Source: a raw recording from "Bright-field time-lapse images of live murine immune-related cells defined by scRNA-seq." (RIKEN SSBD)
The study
The depositors filmed single live mouse cells without labels, then isolated each with an automated cell picker and assigned its type by single-cell RNA sequencing. One set covers three cell lines (T cell, leukemia, hematopoietic progenitor); the other covers primary blood CD4+ T, CD8+ T and B cells.

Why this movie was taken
It is one of many similar recordings, collected to pair a live cell's appearance with its sequenced type, and was not chosen for any event. The cell was assigned to the hematopoietic progenitor line; the three lines were apparently imaged as a mixture (inferred from the file name). Greyscale transmitted light, one focal plane, Nikon Ti2-E, 20x objective; brightness is optical contrast and depends on focus, not a reporter. 30 frames, 1 min apart, 0 to 29 min. The field is a 32 x 32 µm crop, enlarged 4x to 0.08 µm per pixel, with fixed contrast and no averaging. The crop appears re-centred on the cell in each frame, so travel cannot be measured. Any other cell in view is of unknown type. No treatment or control is recorded; medium, temperature and substrate are unknown.

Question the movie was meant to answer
No specific question is recorded; what do this cell's shape, outline and internal texture look like over 29 min, and do they change?

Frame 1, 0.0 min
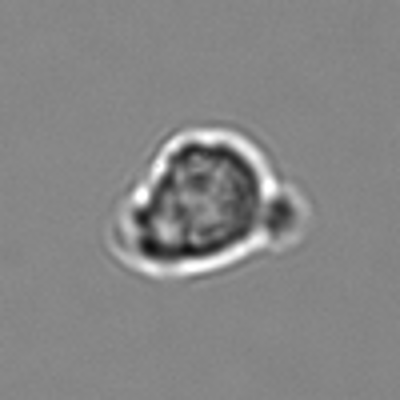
The cell is a murine hematopoietic progenitor, and at the start it is asymmetric rather than the resting sphere a suspended blood cell tends toward. Its body, about 9 to 10 µm across, tapers toward one end, where a paler, thinner margin extends past the dense cytoplasm. At the opposite side sits a rounded knob about 3 µm wide, joined to the body or pressed against it.

In such cells, generally, a thin actomyosin cortex under the membrane sets the outline: actin polymerisation pushes out thin sheets, while myosin tension rounds the cell or squeezes out blebs and a rear uropod. The pale margin is therefore probably a protrusion, and the knob could be a uropod, a bleb, or an attached fragment; one frame cannot decide, nor show which end leads.

Contrast here comes from refraction and focus. The mottled interior probably combines nucleus, which usually fills most of a progenitor, with organelles, but no nuclear boundary can be traced securely. The continuous, sharply refractile edge suggests an intact cell without proving viability.

With no treatment recorded, the movie probes spontaneous behaviour: whether the cell holds this polarity or remodels it over 29 minutes. Because the crop follows the cell, shape can be read but migration cannot.

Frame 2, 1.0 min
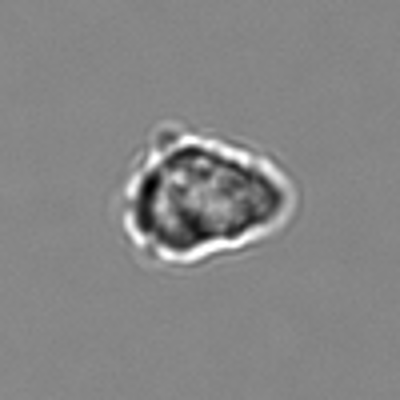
The progenitor has rebuilt its outline within one minute, so the shape at the start was a passing state rather than a stable polarity. The 3 µm knob is gone, and the body now narrows into a blunt, smooth cone on that side. The pale margin at the opposite end has also gone, leaving a broad end with a dense band beneath its edge. A smaller knob, about 2 µm, now sits on the shoulder near that broad end. The body is longer and narrower, roughly 11 by 8 µm, with a shallow indentation along one flank.

In other cells, blebs swell within tens of seconds where membrane lifts off the cortex, then retract over a minute or two as actin and myosin reassemble beneath them. Bleb turnover with uneven cortical contraction therefore probably explains the change and makes a persistent uropod less likely. However, a rolling cell could have carried the same knob to a new position, and one-minute sampling cannot exclude that.

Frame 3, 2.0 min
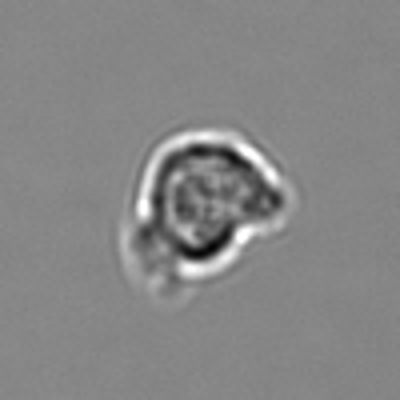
The progenitor now pushes out a new thin protrusion while drawing its main body into a rounder shape, about 9 µm across. A pale, mottled lobe extends roughly 3 µm from the broad end. Its faint edge suggests little thickness, so it is probably an actin-driven sheet or ruffle, although a cluster of low-density blebs would look similar.

Roughly opposite, the cone has narrowed to a short beak set off by a notch, as if the cortex were contracting around its base. The small shoulder knob is no longer visible; it may have retracted, or been carried out of view or into the new lobe.

The narrow side has carried a knob, a cone and now a beak, while a pale margin has returned to the broad side. My earlier note was therefore too quick to dismiss stable polarity: a uropod-like rear with a fluctuating front is plausible, though cell rotation and unmeasured travel leave this unproven.

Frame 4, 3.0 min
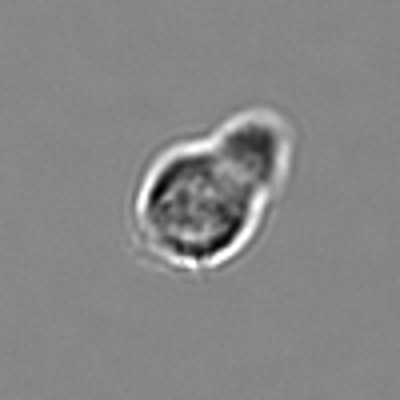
The progenitor has switched sides: it withdraws the thin protrusion and swells out a large lobe roughly where the beak was. The mottled lobe has shrunk to a faint trace at the edge, while the new one is about 4 to 5 µm across and joins the 9 µm body through a broad, shallow neck, giving a pear-like shape.

The lobe is smooth and rounded, and its cytoplasm is more uniform than the mottled body. This suggests that fluid cytoplasm moved in while the nucleus and most organelles stayed behind. Cortical contraction in the body probably raised the pressure and drove cytoplasm through a weak patch of cortex, as in a large bleb, although an actin-driven pseudopod would look similar.

The swelling weakens my previous suggestion of a uropod-like rear on this side, because that pole can expand too. Rotation could still have carried the earlier protrusion round. The unequal lobe, formed within a minute, makes division unlikely.

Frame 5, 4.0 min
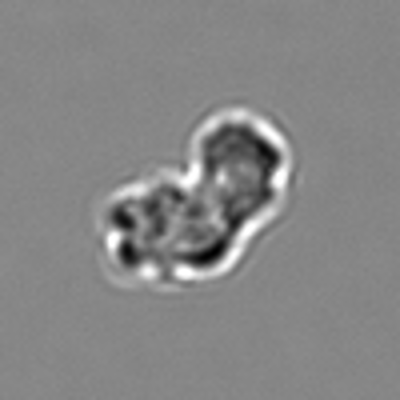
The progenitor is enlarging the new lobe and flattening as it does so, turning the pear shape into a bent two-part cell. The lobe has widened to about 6 µm and gained a dense rim with faint mottling, but its interior is still finer-textured than the body. Fluid cytoplasm therefore probably continues to dominate it, and any organelles that have followed are few or out of focus. The cell has lengthened by about 3 µm while the original body has lost its roundness and narrowed to roughly 7 to 8 µm, as expected if its cortex is squeezing material forward. The cell's projected area has also grown by about a quarter, too much for contents simply changing place, so it has probably become less tall.

In blebbing cells, expansion typically stops within 10 to 30 seconds (PMC4632591), so a lobe still growing after a minute fits a broad amoeboid pseudopod better than the short-lived bleb I favoured, although some large blebs do not retract (PMC9337749). The sharp notch lies on one flank only, which suggests bending or local contraction rather than a division furrow.

The far end of the body has become knobbly, with a faint fringe beyond it. Small blebs, ruffles or membrane folding during retraction could each produce this.

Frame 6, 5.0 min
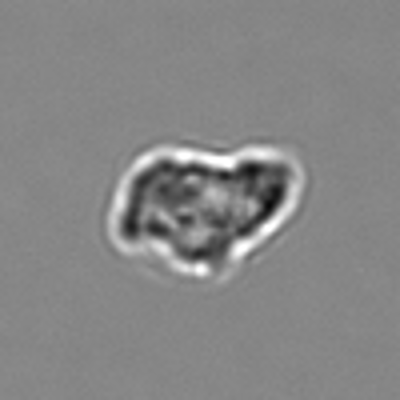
The progenitor has given up its bent, two-part form and pulled back into one broad, angular body. The deep notch has opened into a shallow dip, the neck has gone, and the cell has shortened by roughly 2 µm. Mottled contents now run continuously through the former junction, so the two parts share one compartment and the notch was not a division furrow.

Either the lobe drew back into the body or the body flowed forward into it; the re-centred crop cannot separate these. If it drew back, my earlier preference for an advancing pseudopod was too strong.

The knobbly far end has smoothed into a blunt margin with a dense band beneath it, so its small bumps were short-lived, as blebs or folds would be. The lobe side now tapers to a corner, and a small bulge points out from one flank. Several corners at once suggest contraction and protrusion spread around the cortex rather than one settled front, though tilting or rolling could contribute.

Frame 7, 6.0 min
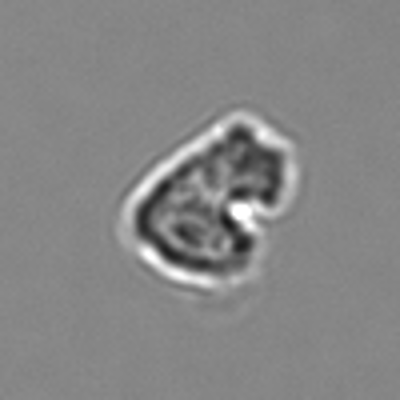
The progenitor has folded deeply on one flank, so its return to a single compact body lasted no more than a minute. A sharp cleft, about 3 to 4 µm deep, now separates a rounded main body from a smaller, angular lobe. The opposite flank is smooth and nearly straight, and a bridge about 5 µm wide still joins the two parts, so this is again one-sided bending rather than a division furrow.

Myosin contraction along that flank probably drew the cortex inward. The two parts could instead have swelled around a patch of cortex that stayed put. The cleft lies near the dip beside the earlier flank bulge, while the former notch has flattened, suggesting that the fold changed flanks; rotation could mimic this.

The intense brightness in the cleft probably comes from light refracted by its curved walls, though a trapped particle is possible. An oval outline has appeared inside the main body, perhaps nuclear or vacuolar, but focus could have revealed it.

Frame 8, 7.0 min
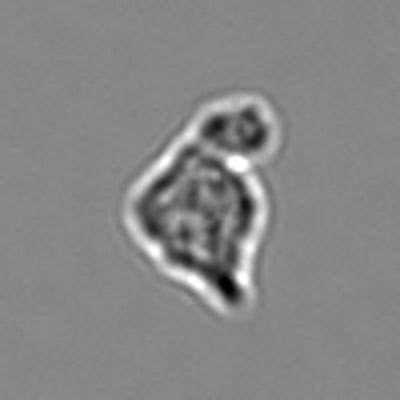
The progenitor has stretched and divided its contents more unequally: a constriction now sets off a small terminal lobe, about 5.5 by 3.5 µm, while the opposite end has drawn out into a narrow, dense tail. The cell is about 3 µm longer. The flank cleft has apparently shifted toward the lobe, leaving a neck of only about 2 to 3 µm where the bridge was roughly 5 µm.

The lobe has shrunk as the body filled out, so cytoplasm probably flowed back through the neck. In another unattached amoeboid cell, the fly fat body cell, travelling actomyosin waves compress and deform the whole cell (PMC12148041); a local tightening of the cortex could act similarly here. A pale band crosses the neck, but the outer edge looks continuous, so thinning or overlap is likelier than separation. The unequal parts again argue against division.

The tail resembles a contracted uropod, though a retraction point held by the substrate, or an edge-on sheet, would look similar. The oval outline has broken up into mottling, so it was not a secure nuclear boundary.

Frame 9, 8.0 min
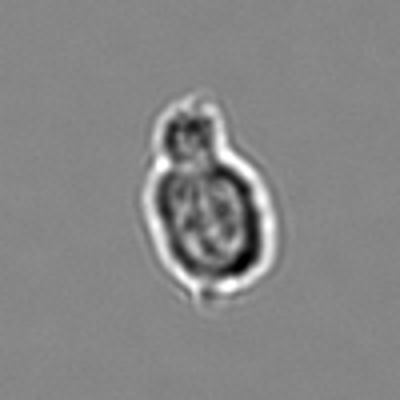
The progenitor has pulled in most of its tail and rounded its angular body into a smooth oval about 10 by 8 µm, while keeping the small lobe at the other end. Only a stub about 1 µm wide remains near the tail's position, so the tail was short-lived. That fits a released retraction point better than a settled uropod, though rolling could also hide a tail. Cortical tension has probably evened out around the body, and the thicker dark rim suggests that it became taller as it rounded, although focus could contribute.

The lobe is now about 4 µm across and in line with the body, through a neck of roughly 3.5 to 4 µm with indentations on both flanks. Mottled contents cross this neck, supporting continuity over separation. The paired indentations suggest a collar-like constriction, so my one-sided bending explanation may have been too narrow; rotation could also expose the second indentation. Faint frills at the lobe's tip are probably small ruffles or blebs, hinting at renewed protrusion there.

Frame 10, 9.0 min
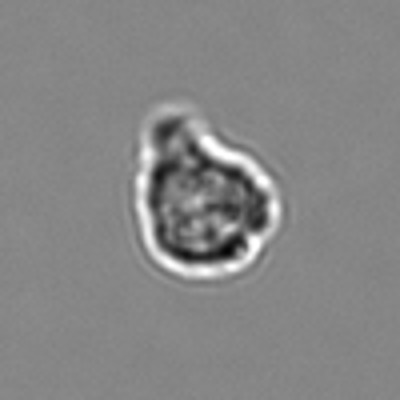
The progenitor is emptying its terminal lobe back into the body while a new bulge rises on one flank, so the site of protrusion appears to be moving again. The lobe has narrowed from about 4 to 3 µm, and its paler contents and weak, blurred tip suggest that it has thinned, or tilted out of focus. The body has meanwhile widened from roughly 8 to 9.5 µm and the cell has shortened by 1 to 2 µm, consistent with cytoplasm flowing back.

The bulge is a shallow cap about 3 µm wide, ending at a sharp notch. Cortical contraction may have pushed cytoplasm out beside a tighter strip of cortex, as in a bleb, though a ruffle or a knob rotated into view would look similar.

The stub at the far pole has gone, leaving a smooth, rounded end, which further weakens a settled uropod there. The lobe's junction is now straight on one side and concave on the other, so the collar-like constriction I suggested was brief or partly a matter of viewing angle.

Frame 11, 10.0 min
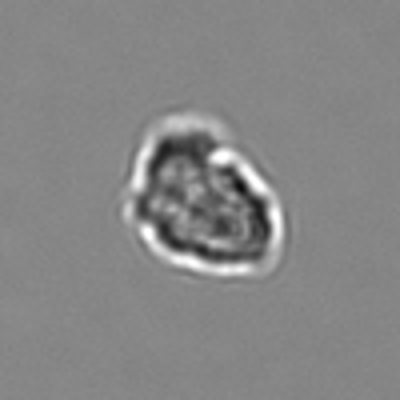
The progenitor is absorbing its narrow lobe into a broader end, so the site I described as emptying has been rebuilt rather than simply withdrawn. That end has widened from about 3 to 5 µm, and mottled contents run continuously into it. Cytoplasm and organelles have probably flowed back in as the neck relaxed, although the body could instead have moved forward around the lobe. A blurred, pale rim about 1 to 1.5 µm wide caps this end, consistent with a thin actin-rich margin or a surface slightly out of focus.

The junction on one flank has sharpened into a notch, while the opposite side is almost straight, which again suggests local cortical contraction rather than a full collar.

The flank bulge and its notch have gone within a minute, as a retracting bleb would, and a new nub about 1 µm wide points from the other flank. However, a partial turn of the cell could have carried the bulge, notch and lobe to these new positions.

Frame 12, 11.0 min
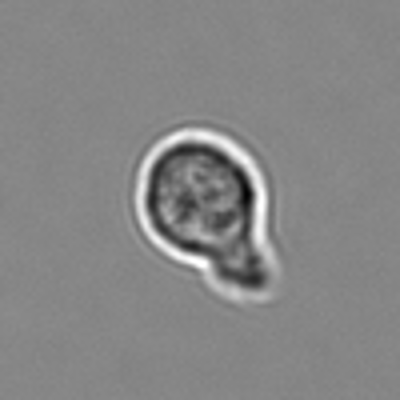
The progenitor has again switched poles: the broad end it was rebuilding has rounded off, and a compact lobe now projects from roughly the opposite side. The angular body has become a smooth, nearly circular form about 8.5 µm across, with the notch and small nub gone. Its even, strongly refractile edge suggests that cortical tension has become more uniform and the body taller, although focus may contribute.

The lobe is about 4 µm wide and is hardly any narrower where it joins the body, so it is a blunt stub rather than a knob on a tightened neck. Rounding probably raised the internal pressure and pushed cytoplasm through a softer patch of cortex. However, the lobe's angular, dense end and pale, blurred margin look less like a simple smooth bleb than an actin-rich protrusion or a contracted uropod.

The rebuilding I described at the other end was therefore short-lived, unless the cell turned and carried that end round. The coarse mottling stays mainly in the body, so the nucleus probably remains there.

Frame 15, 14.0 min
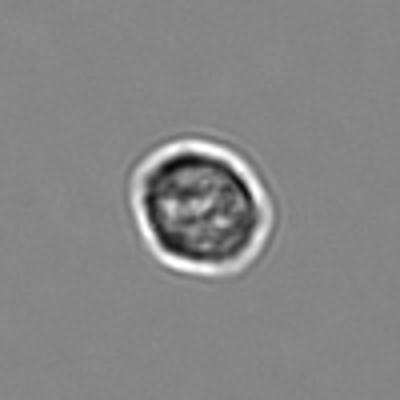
The progenitor pulled its lobe in within a minute of the last view and then stayed compact, its longest pause in large-scale protrusion so far. By 12 min only a flattened edge marked the lobe's site, and the body had widened slightly to about 9 to 9.5 µm, as expected if the lobe's small volume flowed back in. The cell's projected area fell by about an eighth as it did so, suggesting that the rounded cell also became taller. No shed fragment is visible, though a lobe tucked above or below the body could be hidden.

The cortex was not entirely quiet: at 13 min a tiny nub, under 1 µm, and a faint fringe broke the outline on the former lobe's side, and both were gone a minute later. The internal mottling kept its pattern from 12 to 13 min with a turn of only about 20 degrees, so rolling did not carry that nub round; it was probably a small bleb or retraction remnant on locally weaker cortex.

At 14 min the near-circular cell has become bluntly angular, with softer edges at two roughly opposite corners and coarser internal contrast. Uneven cortical tension is probably returning, perhaps before new protrusion, although tilt or focus could contribute. Such rapid withdrawal makes the contracted uropod I suggested at 11 min less likely.

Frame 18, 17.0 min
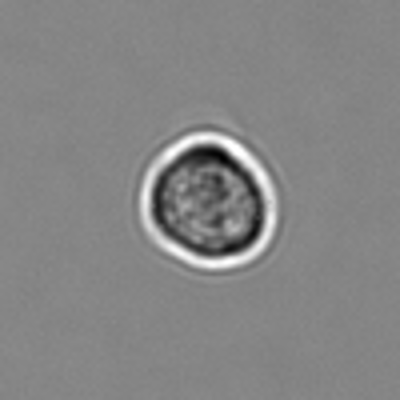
The progenitor broke its pause with a brief burst of cortical activity, then rounded up again, supporting the suggestion that uneven tension would precede protrusion. At 15 min its outline became scalloped, with shallow bumps and a notch on one flank. Small blebs or ruffles, or local contraction between softer patches of cortex, could each produce this.

By 16 min the activity had focused on that flank: the cell extended a broad, blunt cone there, reaching about 10.5 µm long, while the opposite side stayed smooth. Mottled cytoplasm filled the cone without a neck, so this was a broad, shallow protrusion unlike the earlier lobes.

By 17 min the cone was gone and the cell was about 9 µm across, with a continuous dense rim and finer interior texture. Cortical tension has probably evened out and made the cell taller, although rotation could hide the cone and focus could alter the texture. One pole remains slightly pointed, with a very faint fringe beyond it, perhaps a thin actin-rich sheet or only a diffraction fringe.

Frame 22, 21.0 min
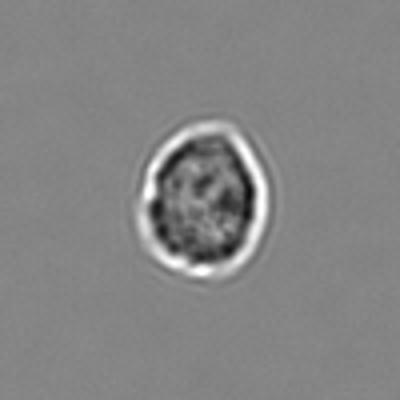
The progenitor deformed, rounded and deformed again, so the even tension I inferred at 17 min was only momentary. At 18 min the cortex buckled into a polygon with bumps and a sharp notch on one flank, probably from patchy contraction and small blebs. A minute later the cell was round again with a dense rim.

By 20 min it had pushed out a broad lobe, about 6 to 7 µm wide and 4 µm long. The lobe is paler and only about half as strongly mottled as the body, so mainly fluid cytoplasm probably entered while the nucleus stayed behind. Indentations mark both flanks, but they are so shallow that the junction is hardly narrower than the lobe, which gives little support to a collar-like constriction. The lobe was absorbed within a minute, which argues against division.

This time the cell did not become round: it is now an oval about 10.5 by 8.5 µm, lying roughly across the lobe's axis, with a pale, blunt pole and small nicks along the opposite margin. Either a new site is protruding or the cell turned; neither supports a stable front.

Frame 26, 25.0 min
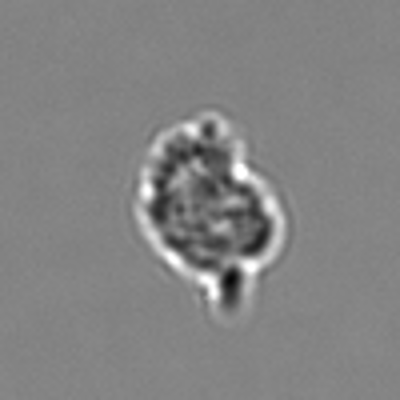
The progenitor rounded up once more, then left the compact form it had kept since 12 min and ended with projections at both poles. At 22 min a shallow, paler cap bulged from one flank beside a sharp notch, probably a broad bleb or ruffle. It was absorbed by 23 min, leaving a nearly smooth cell about 8.5 to 9 µm across, its smallest outline so far. The bright centre and concentric shading probably reflect a taller cell acting as a lens, so they do not identify the nucleus.

At 24 min mottled cytoplasm filled a blunt cone flanked by paired indentations. By 25 min that pole carried a small knob beside a one-sided cleft, the opposite flank was finely beaded, and a dense tail, about 1.5 by 3.5 µm, had appeared at the other end. The projected area grew by about a third in these two minutes. That is too fast for growth, so the cell has probably flattened as its cortex gave way at several places at once.

Strong cortical contraction could squeeze out both projections, or the tail could be a uropod or a retraction point held by the substrate; its blurred tip may lie out of focus. The tail recalls the one at 7 min, so I should keep a transient front–rear axis possible, though which end leads remains unknown.

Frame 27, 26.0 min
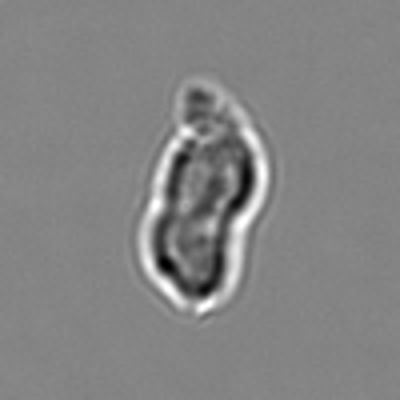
The progenitor has aligned its whole body along the axis between its two projections, becoming a long, waisted cell rather than a rounded one with appendages. Without the tail it has lengthened from about 12 to 17 µm, while the body has narrowed from about 9.5 to 6 or 7 µm. Contraction along both flanks has probably squeezed cytoplasm toward the poles.

The small knob has been replaced by a pale, mottled lobe about 4 µm long, probably a thinner, actin-rich protrusion or a cluster of blebs. The dense tail has gone, leaving a smooth blunt end, so it was withdrawn or merged into the lengthening body. The lobe could be a front and the blunt end a rear, which strengthens the case for a transient axis without proving direction.

The mid-body waist, about 5 µm wide, has slightly offset indentations, and contents continue through it. It could be a cortical constriction like those of migrating lymphocytes. The near-equal halves make division worth considering, but no separated chromosome masses are visible.

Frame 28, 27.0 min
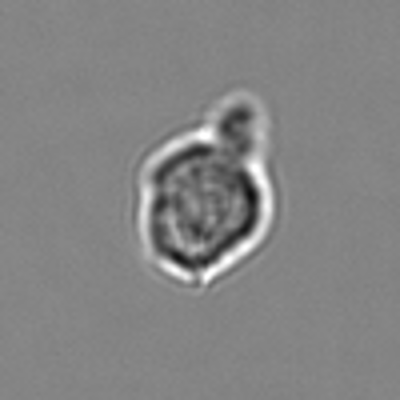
The progenitor has released its mid-body waist and gathered its contents into one compact, angular body about 9 by 10 µm, while keeping the lobe at one pole. The whole cell has shortened from about 17 to 14 µm, and mottled cytoplasm now fills the former waist with only a shallow dip left on one flank. Reversal within a minute argues strongly against the division I considered at 26 min; a transient cortical constriction fits better.

The lobe is still about 4 µm long but has narrowed where it joins the body to about 2.5 µm, and its pale, blurred edge suggests that it is thin or lies out of focus. Opposite it, the blunt end now comes to a shallow point. The lobe's survival while the body was remodelled gives the transient axis some support. It could be an actin-rich front with the rear drawn up behind it, or a trailing uropod; without travel, neither is favoured. Its slight swing toward one shoulder could reflect local bending or rotation.

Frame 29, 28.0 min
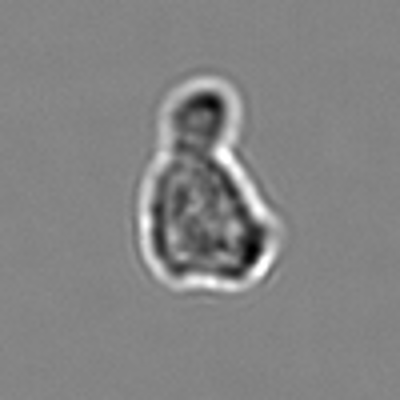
The progenitor is filling the lobe it kept through the last remodelling, and its body is tapering toward it. The lobe has widened from about 3 to 4.5 µm and gained a dense rim around a paler centre, while the cell has lengthened by about 1 µm. Contraction in the body probably pushed cytoplasm through the neck, which has opened slightly from about 2.5 to 3 µm, although a lobe moving into focus would also look denser and better defined. The lobe has lost its mottling and is now about as finely textured as the body, so texture cannot place the nucleus, though so narrow a neck would leave it little room to pass.

At the other end, the shallow point has become a broad, slightly dented margin with two corners. One corner is very dense and has a faint fringe, perhaps folded membrane, a thickened cortex or a small new protrusion.

A lobe seen in three successive frames favours a supported protrusion over a brief bleb. Its knob-like shape would suit a uropod behind a broad front, but a pseudopod filling at the front remains equally possible. Its return to the body's midline makes the earlier swing a passing bend or turn.

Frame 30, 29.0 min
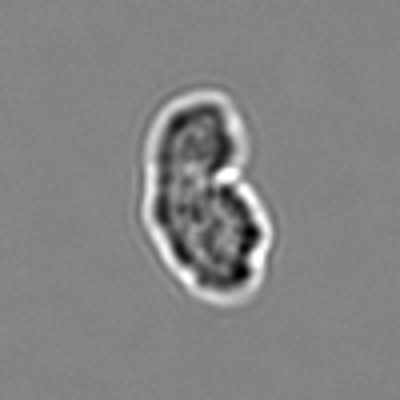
The progenitor is moving more of its contents into the lobe, turning a body with a knob into a bent cell with two more nearly equal parts. The lobe has widened from about 4.5 to nearly 6 µm while the body has narrowed from about 9 to 7 µm, with little change in length. The neck has opened from about 3 to 4.5 µm, so contraction in the body has probably driven cytoplasm through it. Mottling now crosses the junction as strongly as it marks the body, suggesting organelles have followed, though the nucleus cannot be placed.

The shoulder on one flank has deepened into a sharp cleft, while the opposite flank is nearly straight. Local contraction, or swelling on both sides of a fixed patch of cortex, fits better than a division furrow. At the far end, the dent has rounded out and a small notch separates two dense bumps, probably folds or blebs.

The lobe's growth weakens the uropod reading I offered at 28 min and favours a broad pseudopod, although travel is unmeasured. The recording ends with the cell still remodelling: it stayed intact throughout and kept a compact form from 12 to 24 min, but held neither that form nor any single axis to the end.

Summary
This progenitor passes through three phases of remodelling, probably because actomyosin contraction raises internal pressure while softer or actin-rich patches of cortex give way. From 0 to 11 min it deforms strongly: knobs and thin margins come and go (0–2 min), a smooth lobe swells out (3–4 min) and merges with the body (5 min), one flank folds (6 min), a narrow neck and dense tail form (7 min), and further lobes follow (8–11 min). From 12 to 24 min it stays compact, with only shallow bumps, cones and lobes (15–16, 18, 20, 22 min) between rounder views (17, 19, 23 min). From 25 min it deforms strongly again, reaches about 17 µm with a waist at 26 min, releases the waist at 27 min, and enlarges one lobe until 29 min. In the compact phase its projected area is about a fifth smaller than before or after, so the cell is probably taller then and flatter when deformed. It neither divides nor visibly sheds a fragment. These mechanisms are inferred; neither actin nor myosin was labelled.

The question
The movie answers the descriptive question clearly for outline, but only partly for texture. The cell ranged from nearly round, 8.5–9.5 µm across (12, 17, 23 min), through angular or notched (5, 10 min), to long and two-part (7, 26, 29 min). Outlines one minute apart, once centred, overlapped by about 78% in the first phase, 89% in the compact phase and 72% in the last. In a quieter cell of the same line the overlap was about 90%, so strong deformation is not constant in this line. The edge stayed refractile, consistent with an intact cell. The interior stayed mottled, but its coarseness and shading varied with rounding, tilt and focus. Its pattern could be recognised from 12 to 13 min, with a turn of about 20 degrees, but not reliably between other rounded frames one minute apart, so no nucleus or organelle could be followed. Whether any axis marks front and rear is unanswered, because re-centring hides travel and rotation can mimic switching. One cell cannot define its type.

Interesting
1. The cell switched from strong deformation to a compact state of about 12 minutes and back, with no recorded stimulus. Cortical tension, adhesion or both may have changed: a more even cortex, or loss of a hold on the substrate, would each round the cell. The switch is clear; its cause is not, and the smaller alternation within the compact phase is no greater than the normal changes of quieter cells except around 20 min. In fly fat body cells, stochastic actomyosin waves lead to either elongation or rounding (PMC12148041), which offers a model. Imaging myosin, F-actin and substrate contact every few seconds, with and without a myosin inhibitor, would test this.

2. Sharp clefts often cut one flank while the opposite flank stayed smooth or nearly straight (6, 10, 29 min). Local contraction, or swelling around a fixed patch of cortex, could cause this. I am moderately confident in the asymmetry, less so in the mechanism. Three-dimensional imaging of labelled myosin and membrane would separate these possibilities from rotation.

3. Some lobes were smoother inside than the body when first seen (3 and, most clearly, 20 min), and mottling was continuous once they merged (5, 21 min). Fluid cytoplasm may enter first, with organelles following. The last lobe does not fit neatly: it was already mottled at 26–27 min, smoother at 28 min, and joined to the body by mottled contents at 29 min. Confidence is low to moderate, because focus could mimic filling. Nuclear, mitochondrial and actin labels, in an uncentred field, would test this and show whether such lobes lead migration.

